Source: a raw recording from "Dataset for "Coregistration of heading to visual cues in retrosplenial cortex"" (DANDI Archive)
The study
The authors image calcium activity in posterior dysgranular retrosplenial cortex of awake, head-fixed mice inside a round, air-floated chamber with visual cues on its wall. They ask how this cortex aligns the sense of heading with visual landmarks.

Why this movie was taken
It is one of many recordings, not chosen for what it shows, and may be uneventful. A motor turns the chamber (wall and floor) around male mouse SKKS100; this is the first rotation block, lit according to the protocol. Excitatory neurons express GCaMP6s (Slc17a7-Cre transgenic), which brightens when calcium rises with firing. One two-photon fluorescence panel, 480 x 480 pixels, 1.36 µm per pixel (about 650 µm across). 150 frames, 0.4 s apart, 0 to 59.6 s (timed at 10 raw frames/s as in the paper; the file states about 20). Heading starts at 24 degrees and changes by about 20 degrees per second; full turns end at 18.8, 37.2 and 55.7 s. Cue positions are not recorded. Each frame averages 4 raw frames, so faster changes are blurred. The view is a central crop, lightly smoothed, with fixed contrast; sideways motion was corrected, but focus shifts remain. The picture may be rotated or mirrored.

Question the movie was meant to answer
Does the activity of individual neurons relate to heading as the chamber turns, and if so, how?

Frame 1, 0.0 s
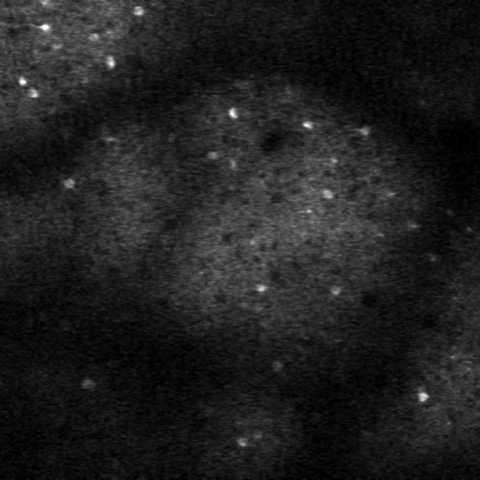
Excitatory neurons of the retrosplenial cortex are at work here, embedded in a dense felt of their own dendrites and axons, the neuropil. Each spike opens voltage-gated calcium channels, and GCaMP6s brightens as calcium enters, then fades over a second or so, so the signal trails firing. In other work, retrosplenial cells combine visual input with head-direction signals from the anterior thalamus, and some fire only over particular headings. Turning the chamber around a fixed head moves the landmarks with little vestibular input, so a cell that follows the cues should brighten once per turn, about every 18 s, at the same heading.

At 24 degrees, activity looks sparse: some two dozen cell bodies stand out against a dim, grainy neuropil, while many small dark spots within it are probably somata with low calcium, nuclei that exclude the sensor, or capillaries in cross-section. The broad dark bands curving around the tissue are most likely shadows of surface vessels, so neurons beneath them are under-sampled rather than necessarily silent. One frame cannot separate a cell firing now from one with high resting calcium or strong sensor expression; the steadily bright cells should reveal themselves by failing to change as heading advances.

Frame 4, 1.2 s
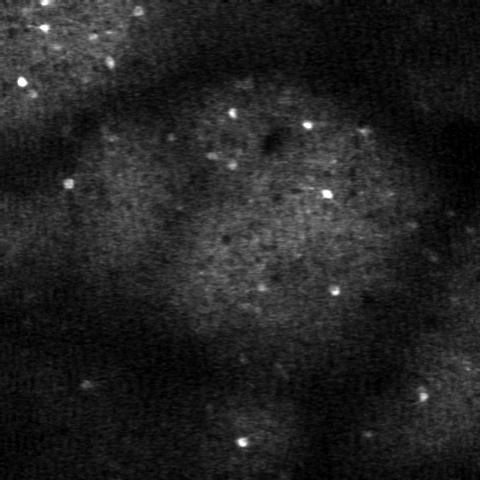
A few excitatory neurons start firing on top of a modest, tissue-wide rise in activity, as the chamber turns through only about 20 degrees. The clearest is a soma right of centre: its GCaMP6s signal climbs over the first 0.8 s and then holds at the display ceiling, as expected when calcium from a short spike burst accumulates faster than it is cleared. The bottom-edge cell more than doubles its signal, and a soma in the lower right of the central patch and the isolated cell at the left also brighten, mainly in the second half of the interval. Of the two bright cells at the top of the patch, the right one gains as well, while the left barely changes and may simply have a high baseline.

The soma left of the lower-right cell of the patch dims gradually, probably clearing calcium from earlier firing, and one upper-left neuron dims too.

The neuropil brightens by about 12% across separate patches at the same time. This could be a shared surge of input, perhaps with arousal, or a brief brain movement, and it probably lifts some of the weaker somatic rises. The staggered timing and the opposite changes still argue that individual cells fire on their own. Heading tuning remains untested until the same heading returns.

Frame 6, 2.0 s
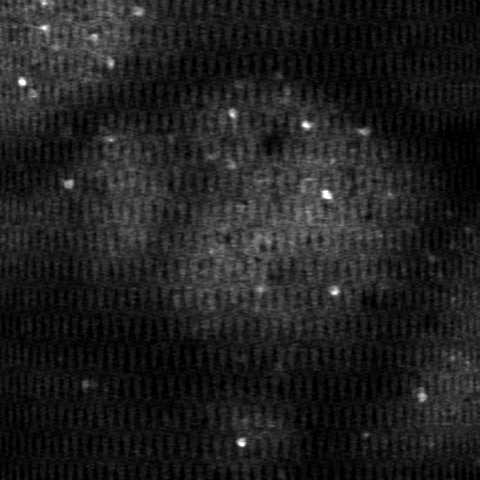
The brightest neuron, right of centre, keeps its calcium high through roughly 16 more degrees of rotation. Its soma stays at the display ceiling, so either it is still firing or GCaMP6s is only slowly releasing calcium from the earlier burst; saturation hides which. No neuron clearly starts a new burst.

Most other cells dim, including two at the upper left corner, the isolated left cell and a faint pair below the top-left bright soma of the central patch, with most of the loss in the last 0.4 s. The neuropil falls back toward its starting level over the same step in every patch, so the shared rise of the first 1.2 s is probably ending, with calcium clearing from somata and processes together. A small slip in depth as the awake mouse moves could add to this, but striped interference becomes strong at 2.0 s and itself draws dark spots across the neuropil, so those spots say little about depth. These dimmings are weak evidence that particular cells stopped firing, and none yet shows a preferred heading.

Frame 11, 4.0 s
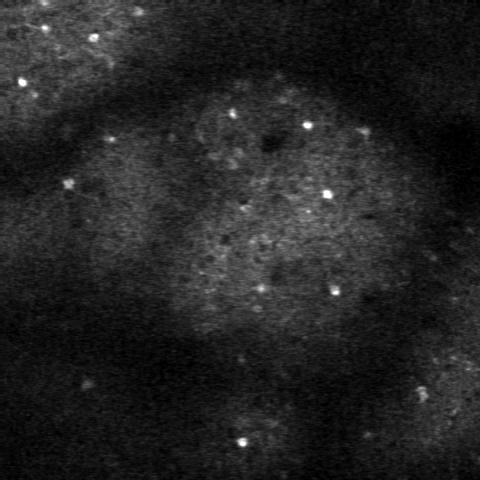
The brightest neuron right of centre probably fires again as the chamber turns through about another 40 degrees: its calcium signal falls below the display ceiling by 2.8 s, then is back there by 3.2 s and stays. A burst on top of calcium still being cleared would do this. However, several other bright somata also dim around 2.8 s, so a shared influence could contribute; the bottom-edge cell recovers only later, so one common cause is not the whole story.

In the last 0.4 s the neuropil brightens by about 15% in every patch at once, and faint somata and fine processes stand out with it. In other cortex, neuropil activity is coherent over long distances and reflects many axons and dendrites (PMC5519560), so a shared surge of synaptic input is a good candidate. A brief depth slip could contribute, since the fine texture of the tissue changes slightly. Against this background, a soma in the upper left corner doubles its signal abruptly and a faint soma in the central patch begins to appear; both are good candidates for new bursts. With the striped interference gone, these comparisons are firmer than at 2.0 s, but heading preference still awaits a second turn.

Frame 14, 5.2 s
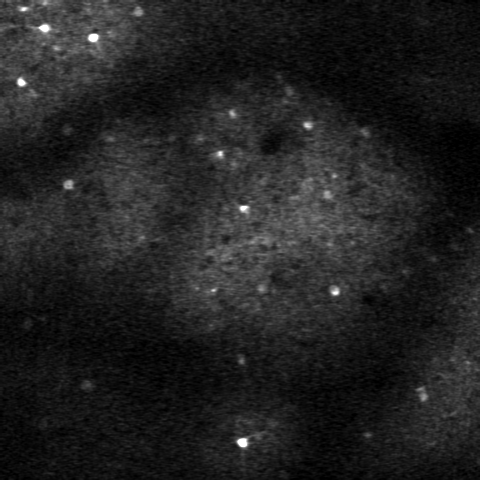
Activity passes from one set of neurons to another while the chamber turns about 24 degrees. The neuron right of centre has probably stopped firing: its soma falls steadily from the display ceiling to barely above the neuropil, as expected when calcium is pumped out and GCaMP6s releases it. Meanwhile a faint soma nearer the patch centre jumps to the ceiling within 0.4 s and stays there, so it probably fired a strong burst. A cell above and to its left climbs more gradually over 0.8 s.

Neurons in the upper left corner also brighten, and the bottom-edge cell grows brighter with a thin process, probably a dendrite, now visible beside it. Calcium in that process or a change in depth could reveal it.

The two top somata dim modestly, which a depth slip could explain, but neighbours changing in opposite directions at different speeds favour real firing. If heading drives this handover, it should recur near 23 s.

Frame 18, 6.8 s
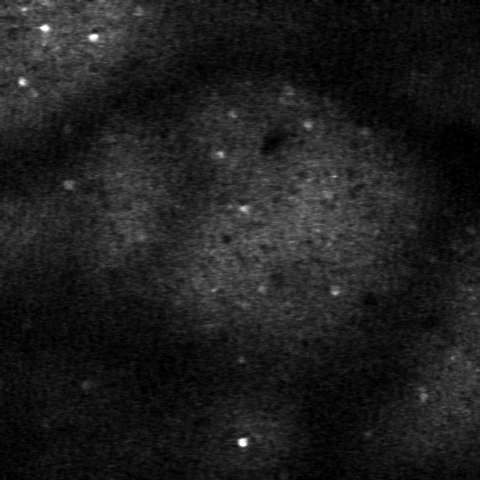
Few new spikes seem to be reaching these neurons as the chamber turns another 32 degrees or so. The central cell that fired at about 5 s loses its GCaMP6s signal in steps over 1.6 s, a pace that fits calcium being cleared after one burst. The neuron right of centre sinks almost into the neuropil, which supports the earlier reading that it had stopped firing. No soma clearly begins a new burst.

However, the lower-right cell, the top somata and the isolated cell at the left dim together, although most had shown no clear recent burst. The neuropil keeps much of its brightness while its dark spots change and the dendrite-like process beside the bottom-edge cell vanishes, so a depth slip probably adds to the loss. The bottom-edge cell and two upper-left neurons stay bright, perhaps because they are still firing, though saturation could hide a fall. The shared fading says little about heading.

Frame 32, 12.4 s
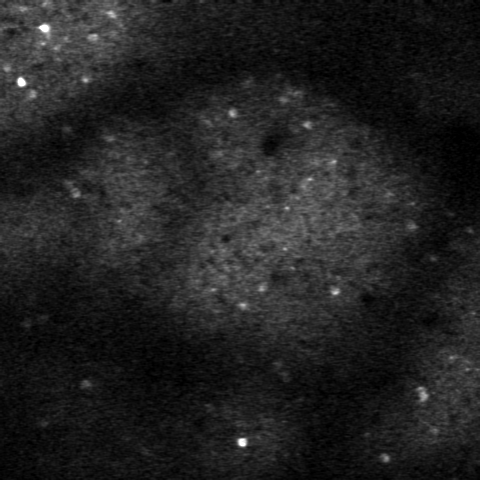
Activity shifts to a different set of neurons as the chamber turns about 110 degrees, though part of this turnover is probably a new depth of view. The central cell that fired near 5 s sinks into the neuropil by 8.8 s, as expected if it stayed quiet while calcium was cleared. A soma at the lower edge of the central patch emerges at 8.8 s, and one near its top left brightens from 9.6 s; both stay visible to 12.4 s, longer than one brief burst would last.

The best candidate for a new burst is a soma near the lower right corner, which rises from 10.8 s, peaks near 11.6 s and is already dimmer at 12.4 s. An upper-left neuron climbs over the same seconds. Beside the isolated left cell, a second, lower soma about 17 µm away emerges by 8.4 s while the first keeps fading, so these are two neurons whose signals move in opposite directions. The lower-right cell shows a faint second lobe, either its own cytoplasm or a neighbour, and the neuropil's fine pattern has changed slowly since about 5 s, so gradual drift in depth remains likely.

The bottom-edge cell stays bright throughout, so it shows no obvious heading preference yet. If heading drives the corner cell, it should brighten again near 30 s.

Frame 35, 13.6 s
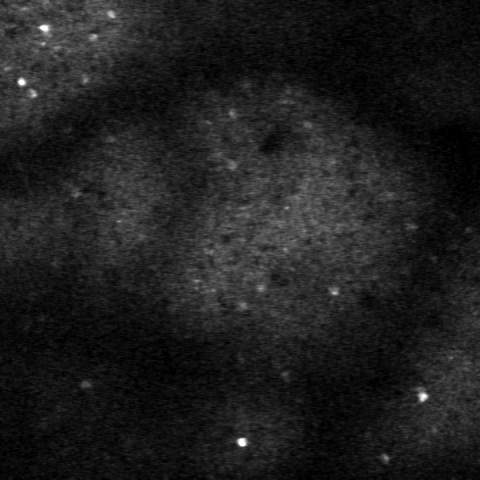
The lower-right neuron probably fires during these 24 or so degrees of rotation, while much of the surrounding tissue fades. Its soma brightens by about 80% in the last 0.8 s, with its shape otherwise kept: the faint upper lobe is still there, now outshone by the brighter lower part. Because it gains while its neighbours lose signal, firing explains it better than a shared change of focus.

Across the central patch, the top somata, the lower-edge somata and several fine bright points, perhaps dendrites or boutons, fade together. The neuropil dims by about 8% in every patch over the same second, falling back from a brief rise at 12.4 s, so the tissue may simply be leaving a short shared bout of activity. The fine texture and the dark gap near the top, possibly a vessel in cross-section, do not measurably change, so nothing shows that the brain has slipped in depth, although a small slip cannot be excluded.

Against this fading, a soma below and left of that gap emerges by 13.2 s and persists, so it may have begun firing. Two upper-left neurons brighten from about 12.8 s and stay at least as bright; they are further candidates. The bottom-edge cell remains at the ceiling. If heading drives the candidates, they should brighten again near 31 to 32 s.

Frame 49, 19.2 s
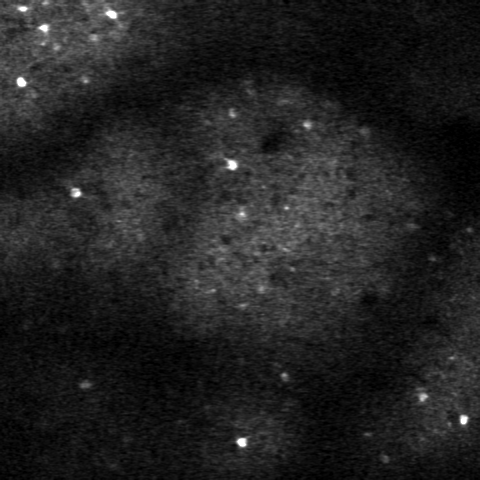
Several retrosplenial neurons begin firing in sequence as the chamber completes its first turn at 18.8 s. The soma below and left of the dark gap climbs from faint at 13.6 s to the display ceiling by about 17 s and stays there. This slow rise suggests repeated spikes adding calcium faster than it is cleared, and strengthens the earlier case that it had begun firing. A cell near the right edge, below the lower-right cell, appears by 15.6 s, and an upper-left neuron reaches the ceiling by 17.2 s. At the left, the lower of the two isolated cells stays fairly faint until after 17.2 s, then brightens sharply to 18.8 s, while its upper partner remains dim; a central soma follows by 19.2 s.

Meanwhile the lower-right cell first brightens further and then dims. The dark gap keeps roughly the same shape, so a depth slip explains these staggered changes less well than firing does.

The neuron right of centre has not yet visibly repeated its opening burst, but only 0.4 s of the second turn has passed.

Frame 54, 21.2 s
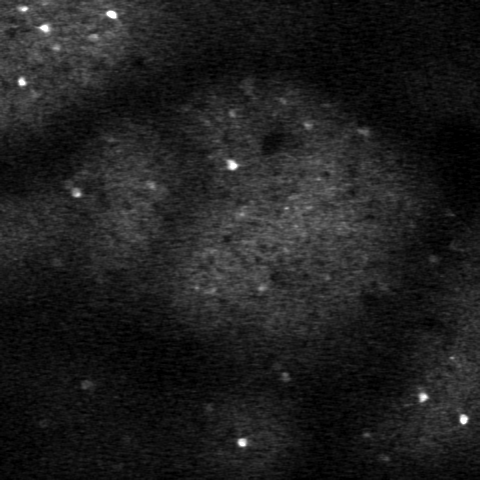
The second turn gives the first direct test of heading, and the neuron right of centre does not repeat its opening activity. Its calcium was at the display ceiling for most of the same headings on the first turn (about 0.4 to 2.4 s), yet no bright soma appears there now. That weakens the case that a fixed heading drives it, although drift may have carried it out of the imaging plane.

The central soma that brightened by 19.2 s loses about half its signal over 2 s and is left as a faint blur, and the lower isolated left cell dims too, as expected when calcium is cleared after brief bursts. The soma below and left of the dark gap holds at the ceiling, so it is probably still firing, though saturation hides any partial fall.

The lower-right cell brightens from 20.0 s, and a faint soma emerges in the tissue to the left at 20.8 s and persists. Both are possible new bursts. The neuropil as a whole is slightly brighter at 19.2 s and settles by 21.2 s, so part of the dimming may be shared.

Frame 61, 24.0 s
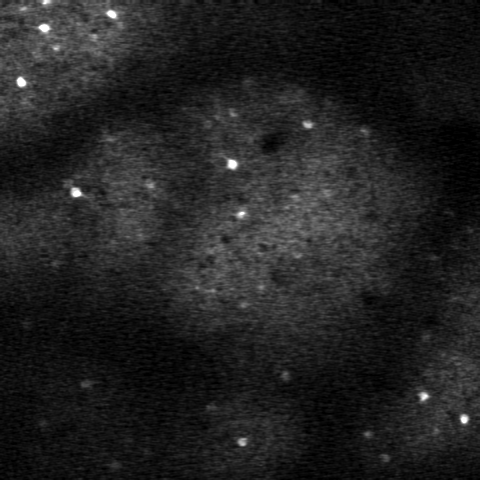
A central neuron fires again, brightening during about 56 degrees of rotation, but it is probably not the cell that fired near 5 s. Its GCaMP6s signal is lowest near 22 s, emerges by 23.2 s and strengthens to 24.0 s, close to the predicted heading. However, its soma sits about 9 µm from the first-turn cell, roughly a cell diameter, while steady neighbours have not moved, and it matches the soma that brightened near 19.2 s. A neuron active twice within 5 s, at headings about 90 degrees apart, does not prefer a single heading.

The lower isolated left cell reaches the display ceiling by 22.0 s and stays there, with a short process, probably a proximal dendrite, showing beside it; this suggests renewed, sustained firing. An upper-left neuron at the edge of the field brightens abruptly at 24.0 s together with one right of the dark gap.

The bottom-edge cell dims by 24.0 s, unlike its first-turn brightening near this heading. The soma below and left of the gap holds at the ceiling, and the neuropil rises only slightly, so these changes are unlikely to be one shared shift of focus.

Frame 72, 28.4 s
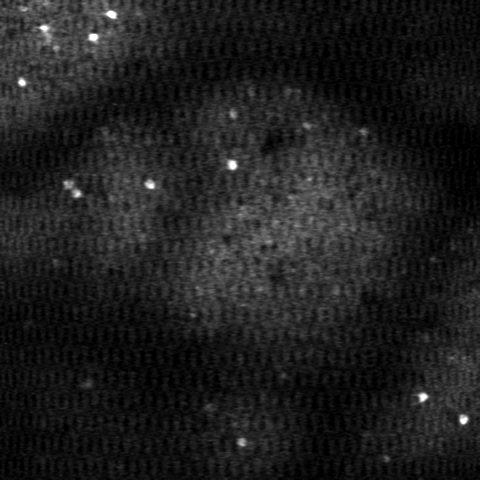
Two retrosplenial neurons probably fire bursts almost together while the chamber turns about 88 degrees. One in the tissue to the left of the central patch and one in the upper left corner brighten sharply by 26.8 s and remain bright, as spiking that fills the soma with calcium would produce. The dark gap and nearby steady soma keep their shape, so a depth slip is less likely, though not excluded.

The central soma loses its signal by 28.4 s. As it fades from 26.8 s, a second small soma, apparently the neighbour just above it that fired near 5 s on the first turn, glows weakly at its upper side, so the two are distinct cells. The first-turn cell had fired about 60 degrees earlier in the turn, which argues against a fixed heading for it. The lower isolated left cell dims from about 27 s while its upper partner strengthens; firing or depth drift could explain that.

A soma near the patch's top left brightens from 25.2 s, peaks at 26.4 s and has half faded by 28.4 s, earlier in the turn than the 9.6 s onset, so any heading match is loose. If heading drives the abrupt pair, they should brighten again near 45 s.

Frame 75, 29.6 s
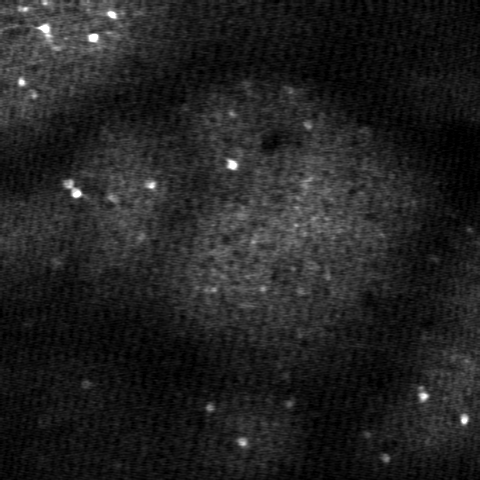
An upper-left neuron probably fires during these 24 or so degrees of rotation, lighting its own dendrites. By 29.6 s its soma looks larger and thin processes stand out to the left and below, as happens when spiking fills soma and proximal dendrites with calcium; the lower process was already faintly visible before. A small depth change could also expose them, and faint somata sharpen near the bottom edge while the lower-right cell gains an upper lobe. Strong striped interference until 29.2 s makes these comparisons uncertain, and the neuropil is slightly brighter everywhere once it lifts.

The lower isolated left cell is a better candidate for renewed firing: its GCaMP6s signal climbs from 28.8 s and nears the ceiling by 29.2 s, before most of that change. The neuron in the tissue to the left dims slightly, consistent with calcium clearance after its burst near 26.8 s, while a faint soma between them emerges at 28.8 s.

A soma near the lower right corner strengthens to 29.6 s. If it is the cell seen at 11.6 s, it roughly meets the prediction for 30 s, but its rise alongside other faint somata makes this weak support for heading tuning.

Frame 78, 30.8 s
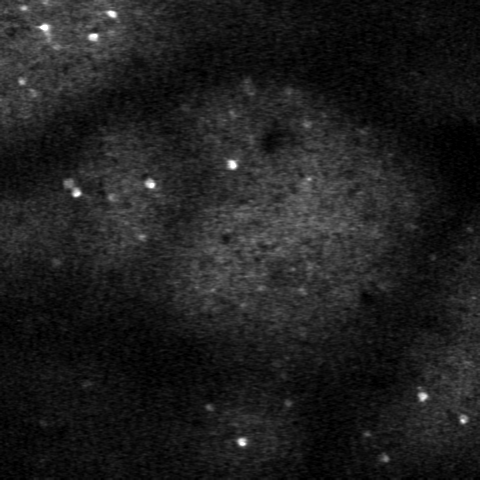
Few neurons begin firing during these 24 or so degrees of rotation; most of the faint ones lose signal. The bottom-edge cell is the clearest exception: its GCaMP6s signal rises sharply by 30.0 s and stays high, as renewed spiking would produce. The neuron in the tissue to the left stays bright and looks rounder, so it may still be firing.

The upper isolated left cell, the lowest upper-left neuron, the right-edge cell and several faint somata fade together. Calcium clearance may contribute, but a round dark spot, probably a sensor-poor soma or a vessel, emerges in the central neuropil as fine processes vanish, so a slight depth shift is likely too.

The soma below and left of the dark gap remains at the ceiling, although it was not yet visible at this heading near 12.4 s. That argues against simple heading tuning, unless depth hid it then. The lower-right corner soma fades slightly, without a clear repeat burst.

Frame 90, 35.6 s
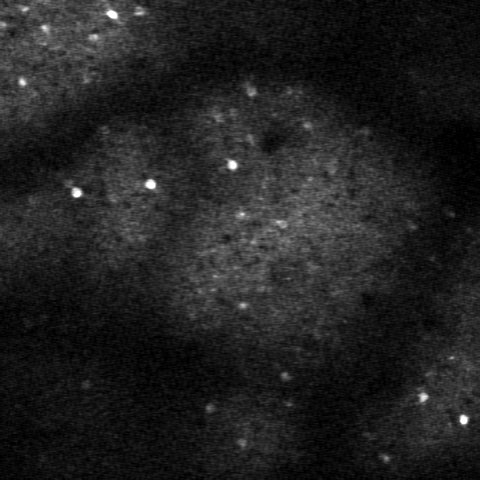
The soma below and left of the dark gap gives only a loose heading match while the chamber turns about 96 degrees. Its calcium falls from 32.0 s to about half by 33.2 s, then returns by 34.0 s and nears the ceiling by 35.6 s, near the headings of its first-turn climb (14.4 to 17 s). However, it had stayed at the ceiling through most headings since that climb, so this looks more like a pause in sustained firing than a tuned response. The lower-right cell dips and recovers with it, and the neuropil is also dimmest near 33.2 s, so a shared dip, or a brief depth slip, probably contributes.

The bottom-edge cell fades from 32.0 s and does not recover, so it has probably stopped firing and is clearing calcium. One upper-left neuron likewise dims from 34.0 s, while the lowest one there brightens sharply at 35.6 s, arguing against a common loss of focus.

Two small central somata emerge at 34.0 s. The right one then weakens while the left and a lower-edge soma strengthen, consistent with staggered firing, though depth drift remains possible.

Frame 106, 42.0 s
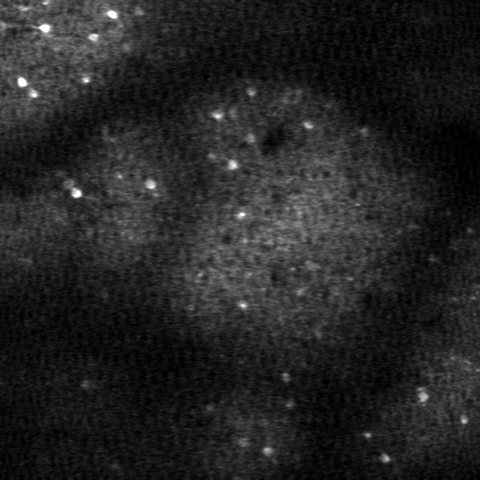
Several neurons switch firing on or off while the chamber turns about 125 degrees. The neuron in the tissue to the left stays at the display ceiling to about 38 s, dims from 40 s and does not recover, as does the lower of the two lower-right cells; both are probably clearing calcium after spiking slows. A bottom-edge neuron emerges at 37.6 s, is bright by 38.4 s and stays visible, consistent with new firing. A soma at the patch's top left doubles its signal between 40.0 and 40.8 s and stays bright, probably the onset of sustained firing.

The left central soma has been steadily visible since the interval began, strongest at 38.8 and 42.0 s, so its brightness at 42.0 s is not a clear repeat of the response expected near 41.5 s. The neuropil rises in every patch at 38.8 s and, more strongly, at 42.0 s, with a trough at 40.0 s, and faint somata and several upper-left neurons strengthen with the second rise. Shared activity would do this; a small depth change could contribute, since the right central soma fades and the tissue's fine texture shifts slightly between 40.8 and 42.0 s.

The soma below and left of the dark gap fades from 36.8 to 40.8 s, at headings where it had held at the ceiling a turn earlier. Its recovery by 42.0 s coincides with the neuropil rise, but its tentative heading match weakens.

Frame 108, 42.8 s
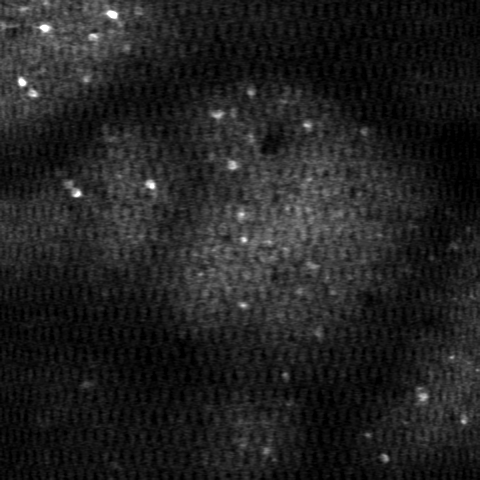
A small central neuron probably fires a new burst as the chamber turns about 16 degrees. It is barely above the neuropil at 42.0 s, stands out clearly by 42.4 s and stays bright to 42.8 s, as expected when spikes load the soma with calcium faster than it is cleared. The heading is close to those at which central somata brightened near 5 s and again at 23 to 24 s. However, this cell lies about 35 µm below the left central soma, several cell diameters away, so it is a different neuron and not the expected repeat.

The left central soma meanwhile dims and broadens, and the neuropil falls back in every patch from its peak at 42.0 s, so a shared rise is ending as the new cell comes up. That opposite direction favours a real burst, though a small depth change cannot be excluded. The neuron in the tissue to the left regains some signal from 42.4 s, perhaps through renewed spiking, ahead of the repeat predicted for 45 s. The second bottom-edge neuron fades, possibly clearing calcium, though returning striped interference makes faint losses uncertain.

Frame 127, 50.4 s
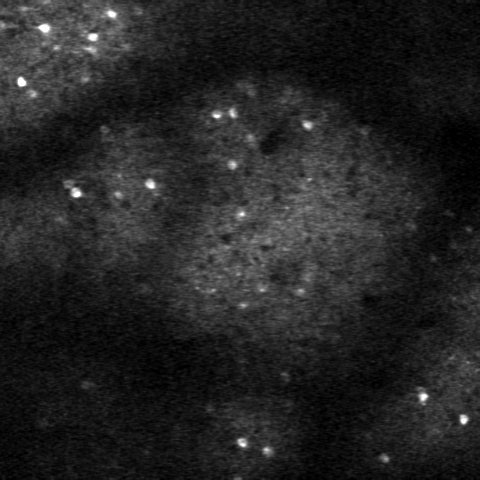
The predicted repeat near 45 s fails to show sharp heading tuning. The neuron in the tissue to the left is bright there, but it stays bright from 42.8 to 50.4 s, through about 150 degrees, so it is probably firing or holding calcium across many headings. A soma at the patch's top left does the same, strengthening by 44.0 s and holding near the ceiling to 50.0 s.

The small central neuron fades from 43.6 s and is lost in the neuropil by about 46 s, which fits calcium clearance after a short burst. The right-edge cell below the lower-right cell brightens by 45.2 s and stays so, much earlier in the turn than its 15.6 s onset, which argues against a fixed heading.

The lower isolated left cell and the lower-right cell dim to about 46.4 s and recover by 48.0 s, while the upper isolated cell keeps fading, so the pair does not move as one. The neuropil dips near 46.4 s and surges by roughly 10% at 48.0 and 50.0 s, again in every patch, and the left central soma rises with the second surge. A bottom-edge neuron climbs from 48.0 s to 50.4 s beside its already active neighbour, which brightens too. A soma right of the patch's top-left cell emerges at 50.0 s and strengthens by 50.4 s, while the tissue's fine texture does not measurably change, so a burst is at least as likely as a new depth.

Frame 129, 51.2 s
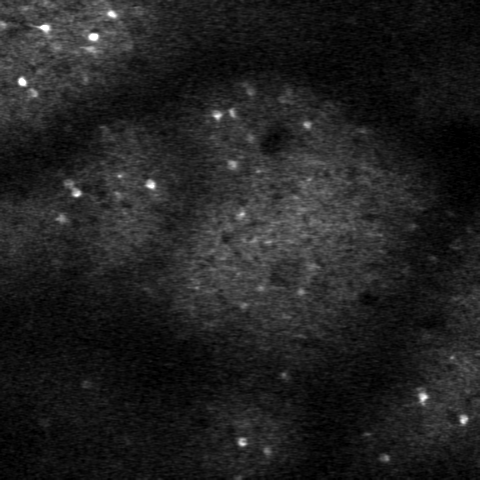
A tissue-wide surge of activity is probably subsiding during this 16 degrees or so of rotation. The lower-patch somata, the central soma and the cell right of the dark gap all fade by 51.2 s, as the neuropil dims by about 5% in every patch. Its fine texture stays as similar as in quiet periods, so a slip in depth is possible but not shown. The soma beside the patch's top-left cell, which appeared at 50.0 to 50.4 s, loses about a third of its signal over these two steps and keeps a crescent shape, a pace that fits calcium clearance after a burst. A thin process, probably a dendrite, stays visible beside an upper-left neuron.

The best candidate for new firing is a neuron below the isolated left pair: its calcium signal grows over both 0.4 s steps while the pair's lower cell dims. Because it rises as most of the tissue fades, spiking is a better explanation than focus. The neuron in the tissue to the left stays bright, again showing no narrow heading preference.

The soma below and left of the gap is dim and diffuse. If heading drives it, its earlier climb should recur from about 51.6 to 54 s.

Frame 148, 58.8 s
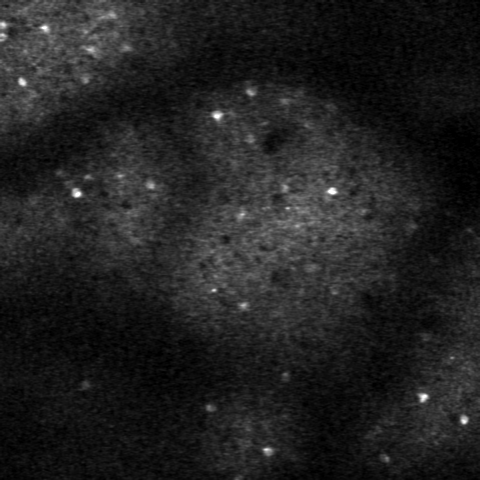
A neuron right of centre gives the clearest new burst while the chamber turns about 150 degrees. Its soma is lost in the neuropil at 51.2 s, faint at 52.4 s and at the display ceiling by 53.6 s, as repeated spiking would produce. It dips at 57.6 to 58.0 s and is bright again at 58.8 s. It lies about 8 µm from the cell that opened the movie, roughly a soma's width, while steady landmarks have not moved, so it is probably a neighbour rather than the same neuron. It also started some 65 degrees before the opening heading, so it gives no support for a repeated heading response.

The soma below and left of the dark gap fails its prediction, losing more than half its signal by 53.6 s instead of climbing. The soma beside the top-left cell fades smoothly over the first 3 s, as calcium clearance would do. The neuron in the tissue to the left also dims by 53.6 s, near headings where it was bright a turn earlier.

Two neighbouring bottom-edge neurons change in opposite directions, the left fading by 56.4 s as the right brightens, which suggests separate firing, although slow depth drift remains possible.

